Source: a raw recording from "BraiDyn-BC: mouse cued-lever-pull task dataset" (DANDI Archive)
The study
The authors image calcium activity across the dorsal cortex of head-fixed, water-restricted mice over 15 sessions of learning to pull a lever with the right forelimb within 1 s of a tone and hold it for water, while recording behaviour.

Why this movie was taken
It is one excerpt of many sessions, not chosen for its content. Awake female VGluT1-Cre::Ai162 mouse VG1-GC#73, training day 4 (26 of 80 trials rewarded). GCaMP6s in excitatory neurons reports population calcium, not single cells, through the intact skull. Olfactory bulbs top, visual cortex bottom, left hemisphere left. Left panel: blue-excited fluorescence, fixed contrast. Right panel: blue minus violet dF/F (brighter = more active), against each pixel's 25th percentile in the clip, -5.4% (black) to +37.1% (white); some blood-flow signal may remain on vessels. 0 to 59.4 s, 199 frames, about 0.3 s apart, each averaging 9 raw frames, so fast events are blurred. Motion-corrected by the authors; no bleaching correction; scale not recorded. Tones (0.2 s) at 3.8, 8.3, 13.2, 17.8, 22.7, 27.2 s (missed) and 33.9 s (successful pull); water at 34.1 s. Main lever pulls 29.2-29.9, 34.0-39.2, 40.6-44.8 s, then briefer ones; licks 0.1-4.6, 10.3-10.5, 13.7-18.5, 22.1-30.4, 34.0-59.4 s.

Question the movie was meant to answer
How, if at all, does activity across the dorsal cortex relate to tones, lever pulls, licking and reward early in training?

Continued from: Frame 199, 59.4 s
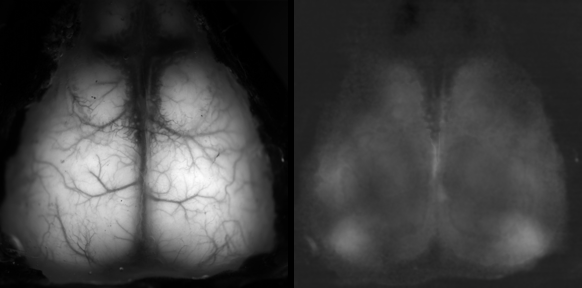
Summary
Glutamatergic neurons across the dorsal cortex work as long-range networks coupled by callosal, thalamic and neuromodulatory inputs. GCaMP6s reports their pooled calcium, smoothed over about a second. Both hemispheres usually rose and fell together, but the active areas kept changing. One pattern joined paired limb somatosensory with lateral frontal and probable orofacial cortex (14.4, 23.7, 34.8, 42.0, 51.6 s). Another joined medial frontal with lateral sensory cortex (6.0-6.3, 13.2, 16.8 s), a third favoured visual cortex (25.2, 49.8, 55.8, 59.4 s), and a retrosplenial burst came at 20.1 s. Deep troughs separated them (3.6, 21.9, 40.2, 58.2 s).

The clearest lateralised response was the right-forelimb pull at 29.2 s, when left forelimb sensorimotor cortex reached the top of the scale by 29.4 s while the right reached about 20%, then 29%. During the rewarded pull, limb activity was nearly symmetric, peaking at 34.8 and 37.8 s, and collapsed around release. Licking then continued to the end while the patterns kept alternating, with limb activity returning at each brief pull. Vessel signals show that blood flow inflated some broad rises.

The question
The movie answers partly. Lever pulling and body movement have the clearest relation: limb, orofacial and lateral frontal cortex rose at every recorded pull onset from 29.2 to 56.8 s, and over 2 s bins forelimb and orofacial activity followed recorded body movement closely (r about 0.9), unlike visual cortex (about 0.2). Similar limb activity without a pull (14.4, 23.7 s) also came with raised body movement, so it is not specific to the lever. Licking alone explains little: bout onsets came with orofacial rises (10.5, 13.8, 22.2, 34.2 s), but cortex also falls silent during licking (3.6, 25.2, 39.9 s). Forelimb and orofacial cortex rose within about 1 s of all six missed tones. Most began from a quiet cortex and similar rises occur without tones, and another day-4 mouse showed no clear equivalent, so this is suggestive; tones can evoke body twitches in mice (PMC13326863). Reward cannot be separated from tone, pull and licking at 34.2 s. One rewarded trial in one session cannot show learning.

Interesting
1. Visual cortex seems to run on a different clock from the limb-orofacial network. It is suppressed at 39.9 and 52.5 s, yet compact patches there light up at 55.8 and 59.4 s. The two share broad rises (r about 0.5) and oppose each other only once the cortex-wide signal is removed (r about -0.4), which that removal partly forces. Eye movements or state-dependent competition could explain it. Confidence is moderate in the separate timing, low in the cause. Correlate it with pupil, eye and face video, with retinotopic mapping and repeats in darkness.

2. Pulls recruited the hemispheres differently: left-dominant at 29.2 s, nearly symmetric at 34.0 and 40.6 s, right-leaning at 51.1 and 53.8 s. Bracing or whole-body effort may mask the crossed forelimb signal. Confidence is low with so few pulls. Compare many pulls using paw tracking, lever force and forelimb muscle recordings.

3. The olfactory bulbs follow the cortex with a delay of about 0.3-0.6 s (r about 0.8), which is why they look bright as it dims (6.9, 39.9, 52.5 s) and dark as it rebounds (59.4 s). Movement-linked sniffing driving mitral and tufted cells is possible; slow blood-flow signal is a serious alternative. Confidence in the lag is fair, in its cause low. Record respiration and image a calcium-insensitive fluorophore.

